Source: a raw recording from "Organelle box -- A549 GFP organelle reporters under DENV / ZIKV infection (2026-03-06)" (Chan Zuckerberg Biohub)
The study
Live A549 human lung adenocarcinoma cells, each well carrying one GFP-tagged organelle marker, were imaged in 3D every 6 h on a spinning-disk confocal. There were two uninfected replicate wells, one Dengue-infected and one Zika-infected. For this marker the archive has 18 uninfected, 9 Dengue and 8 Zika fields.

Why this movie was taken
It is one uninfected control field (well A1), a baseline for the infected wells. It was not chosen for what it shows and may be uneventful. Left: GFP-tagged MAP4, a microtubule marker, as the archive's maximum projection, which may not span the cells' whole depth; gamma 0.7, fixed contrast, brightest parts can saturate. Right: label-free phase, one plane, reconstructed from brightfield. There is no nuclear or membrane channel. No virus was added to this well. 0.353 µm per pixel, so each panel is about 210 µm wide. Only 4 frames, at 0, 6, 12 and 18 h after the first; cells can move, divide or detach unseen between them. No correction for bleaching, drift or focus was added. Fields of one well may overlap and are not independent replicates.

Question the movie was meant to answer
Without virus, what do the microtubule marker and the cells' number, shape and arrangement look like over 18 h, and what, if anything, changes?

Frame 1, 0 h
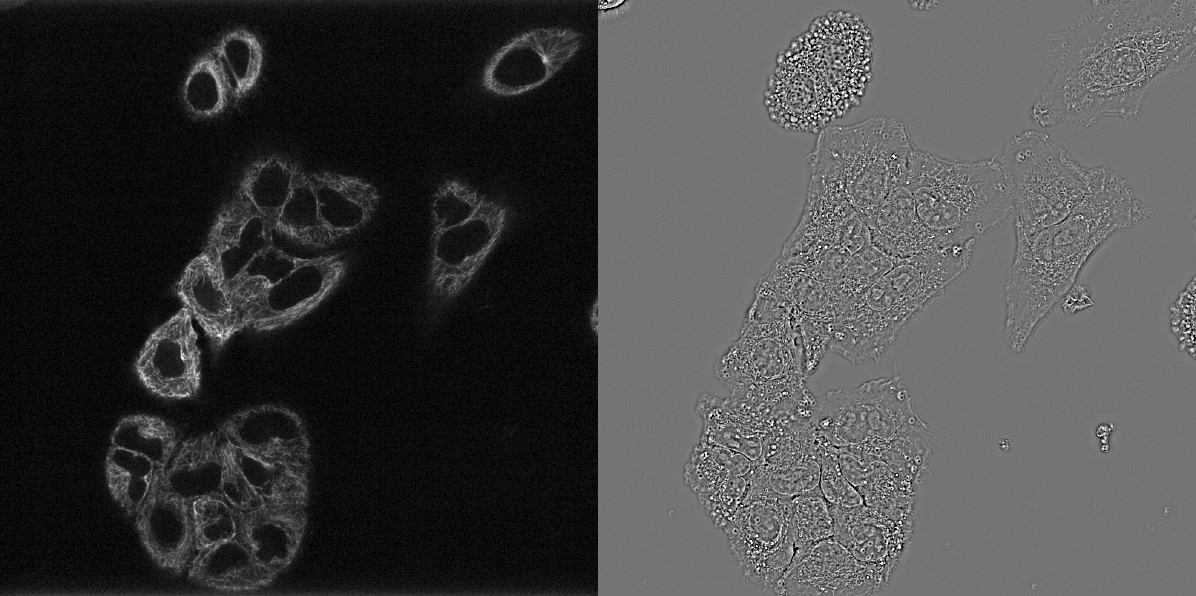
These A549 cells, an epithelial lung adenocarcinoma line, grow as cohesive islands and build interphase microtubule networks that carry organelles, position the nucleus and support cell shape. MAP4 binds along microtubules and helps stabilise them, so its GFP tag reports both the array and how much MAP4 decorates it. In other work, Zika virus remodels microtubules into a cage around its replication sites (reviewed in PMC11891074); this virus-free well shows what growth and time do alone.

The cells are now in interphase as far as can be seen: MAP4 filaments wrap about two dozen dark ovals, the nuclei, which exclude microtubules, and no mitotic spindle is evident. By MAP4 most cells form two islands with a pair standing apart, but phase shows their thin margins already touching, so these are lobes of one loose sheet. An elongated cell at the upper lobe's edge bundles its filaments along its free side, and a cell beyond the pair gathers MAP4 beside its nucleus, with fibres radiating outward, probably from its centrosome. Brightness differs between neighbours, probably through unequal MAP4 expression or cell height.

Flat lamellae therefore reach well beyond the MAP4 signal and either hold few microtubules or lie outside the projected depth. One compact, two-nucleus body is covered in granules or blebs, yet keeps dense MAP4 rings; it may be a poorly spread sister pair or stressed cells.

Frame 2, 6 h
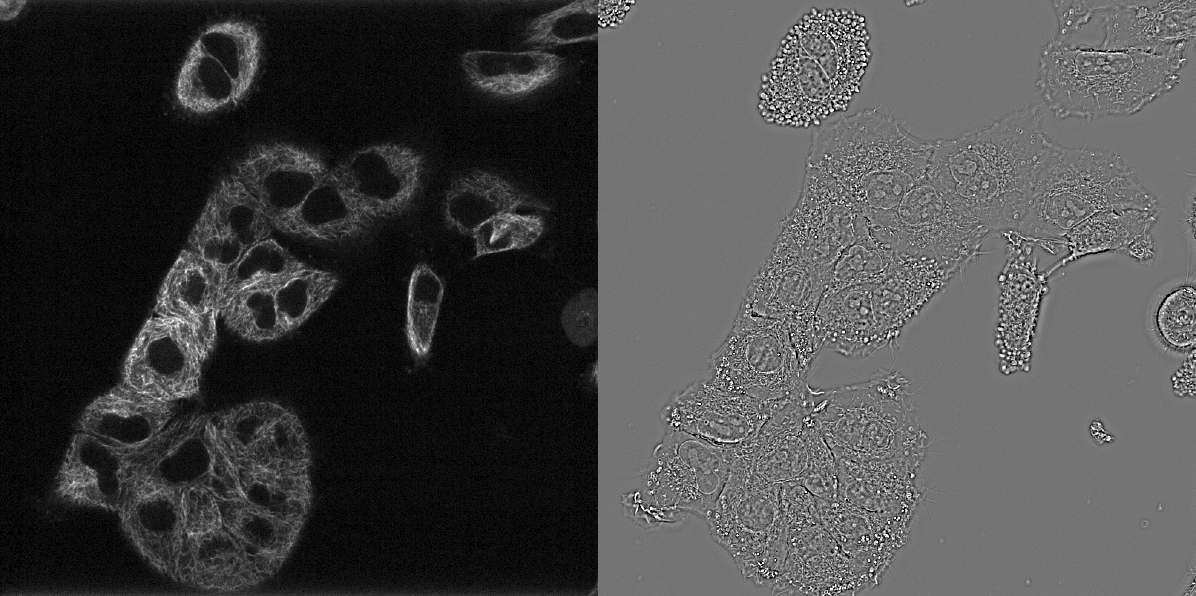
The cells are dividing and spreading while most keep interphase microtubule networks. Where one elongated cell with a single large nucleus bundled MAP4 along the upper lobe's free edge, two smaller nuclei now lie side by side, with a line between them in both MAP4 and phase, so it probably divided and its daughters rebuilt a mesh. The cell with the radiating array now has a neighbour, one of the two being flat-sided; they may be sisters, or one may be an immigrant.

The pair beside the upper lobe has become three cells. Two are narrow and granular, joined by a thin strand in phase that could be a post-mitotic bridge or a retraction fibre; one division in the pair would explain them.

Two cells flanking the lower lobe have spread outward, so MAP4 now bridges a junction that was only thin lamella before. MAP4 mesh also fills more of many cells, through spreading or a shifted imaging depth. The granular body persists, its two nuclei separated by a thin MAP4 septum, favouring an apposed pair.

At the edge, a round cell about 17 µm across has diffuse MAP4 without clear filaments, while straight fibres radiate from it in phase. It is therefore rounding while still tethered, most simply in mitosis with its spindle above the projected depth, though detachment can also leave such fibres (PMC10165398).

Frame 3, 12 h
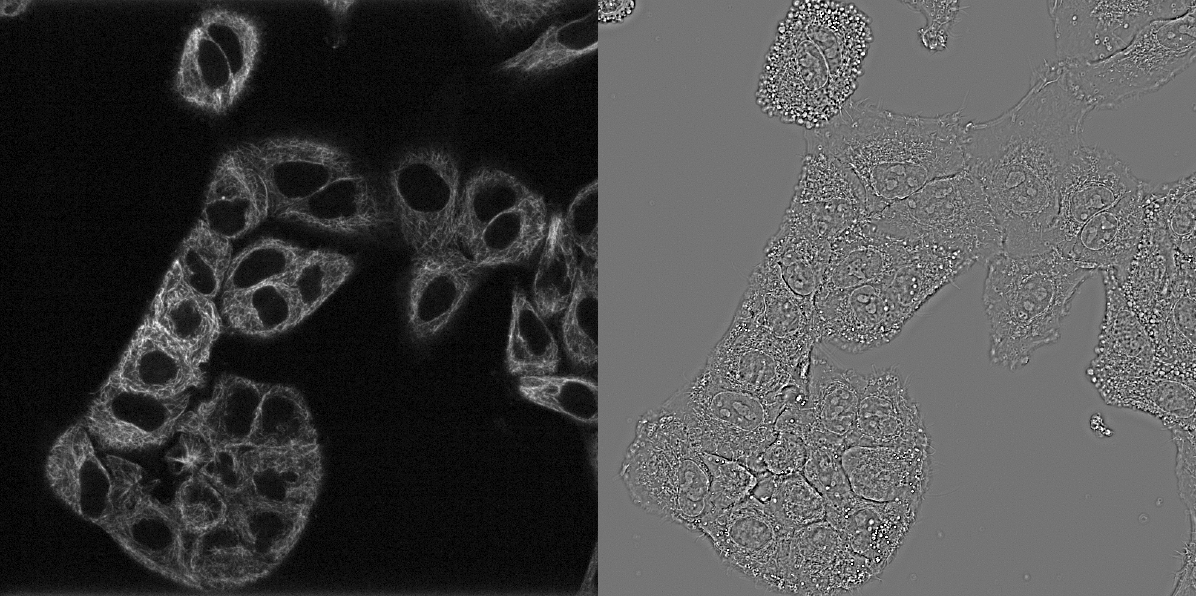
The sheet is growing from within as well as at its margins: the lower lobe now shows two probable divisions. At its corner, a single large nucleus about 20 µm long has been replaced by two smaller ones with a MAP4 wall between them, the usual look of sisters back in interphase. Deeper inside, the cell with one large nucleus is gone, and two compact cells flank a small MAP4-free space where it lay. One holds a bright, star-like MAP4 focus and the other a weaker fan, about 20 µm apart and both on the side facing the space. They are probably new daughters regrowing microtubules from their centrosomes, although no midbody joins them, so chance neighbours cannot be excluded.

The two narrow granular cells beside the upper lobe have flattened: in each, MAP4 bundles along the sides have given way to a mesh around an oval nucleus. This fits daughters respreading after division, though recovery from retraction would look similar. One upper-lobe cell has probably shifted toward them, and broad thin lamellae connect it to the cells beyond.

A cluster of about five granular cells occupies the edge where the round cell lay. One division could not supply them all, so most probably migrated in; the round cell's fate is unknown.

The granular pair keeps filamentous MAP4 after 12 h, arguing against rapid death.

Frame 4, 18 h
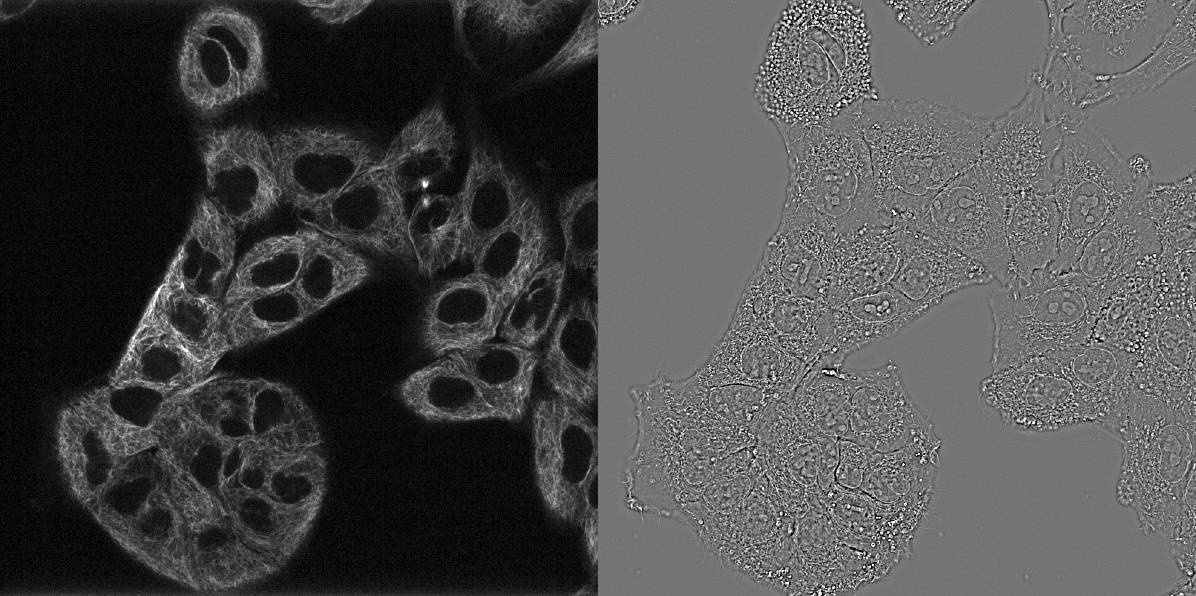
The sheet is still proliferating, and one division is now caught at its end. Where a single-nucleus cell lay between the upper lobe and its neighbours, two daughters with small, irregular nuclei face each other across two intense MAP4 spots about 6 µm apart. A compact dense body sits in the dim gap between them in phase. This is the signature of a midbody: compacted central-spindle microtubules on either side of a dense core. Both daughters already fan microtubules from a focus on the side of the nucleus away from the bridge, so the interphase array regrows before they fully separate. Neither shows the large nucleoli of its neighbours in phase, which also fits very recent mitotic exit.

In the lower lobe the star-like focus is gone. Two interphase nuclei with ordinary mesh now lie where the star and fan cells were, which strengthens the reading that they were sisters.

Cell bodies now fill much of what was thin lamella, and the edge cells have merged with the sheet, although an open bay remains between the upper lobe, the lower lobe and the newcomers. Two cells, probably from the edge cluster, spread into it.

The granular pair still keeps its filaments. MAP4 rings around nuclei persist without virus, so such rings alone cannot indicate infection.

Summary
A549 cells hold an epithelial sheet together while dividing and migrating, and they rebuild their microtubules as they go. MAP4 decorates these filaments. In interphase it shows a mesh around each nucleus, with bundles along some cell edges.

At 0 h, about two dozen nuclei lay mostly in two lobes that look separate by MAP4 but already touch through thin lamellae in phase. By 6 h, one cell at the upper lobe's edge had probably divided, narrow granular cells stood nearby, and a round, tethered cell with diffuse MAP4, probably mitotic, appeared at the field edge. By 12 h, the narrow cells had flattened and regained a mesh, a granular group had arrived at the edge, and the lower lobe showed two probable divisions: a large nucleus replaced by two, and a pair of cells with facing MAP4 foci. By 18 h, two daughters faced each other across a midbody, each regrowing a radial array.

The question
The movie answers this partly. In all four frames most cells keep filamentous interphase MAP4 arrays, with no field-wide collapse. MAP4 brightness within labelled areas stays within about 12%, with a small rise in the first 6 h that also occurs in other wells. The area showing MAP4 roughly doubles (about 19 to 40% of the field), faster than the cells' phase footprint (about 41 to 63%). The extra MAP4 cover therefore reflects more cells plus spreading or a shifted imaging depth; a similar early jump in other wells makes an imaging or culture-wide cause likely. Visible nuclei rise from roughly 23 to 35, by division and immigration in unknown proportions. Cells switch between narrow and spread shapes (6 to 12 h), and existing thin contacts become broad ones. The midbody at 18 h is the clearest division evidence; the others are inferred from nuclei. Perinuclear MAP4 rings occur without virus, so rings alone cannot mark infection. Another field of this well and one of the second uninfected well show similar meshes, growth and midbodies. Six-hour gaps still prevent reliable tracking and division timing.

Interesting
1. The granular pair shares one outline in phase throughout, while its two MAP4 rings at 0 h become tightly apposed across a thin septum, with a curved boundary and a crescent-shaped partner nucleus at 18 h. One cell may be partly enclosing the other, as in entosis. Confidence is low: both cells still reach the outer edge, and an apposed pair with a septum also occurs in the second uninfected well. A membrane dye, E-cadherin staining and full 3D stacks would distinguish them; a ROCK inhibitor, which blocks entosis in other epithelial cells (PMC5505699), would test it.

2. MAP4 filaments run along the sheet's free edges, notably the upper lobe's straight side at 18 h and the lower lobe's rounded margin. Edge tension may align them. The alignment is fairly clear, its cause uncertain. Actin co-imaging and laser cutting of the edge would test it.

3. Cells that have probably just divided carry a granular or blebbed margin in phase: the wedge-shaped pair in the upper lobe and the two narrow cells at 6 h. The margins smooth as the cells spread, by 12 h in the narrow cells and by 18 h in the wedge. Incomplete respreading after mitosis may cause this, but the long-lived granular pair shows that granularity is not specific to division. MAP4 walls between the wedge nuclei favour separate daughters over one multinucleate cell. Membrane and DNA labels with imaging every 5–10 minutes would decide.

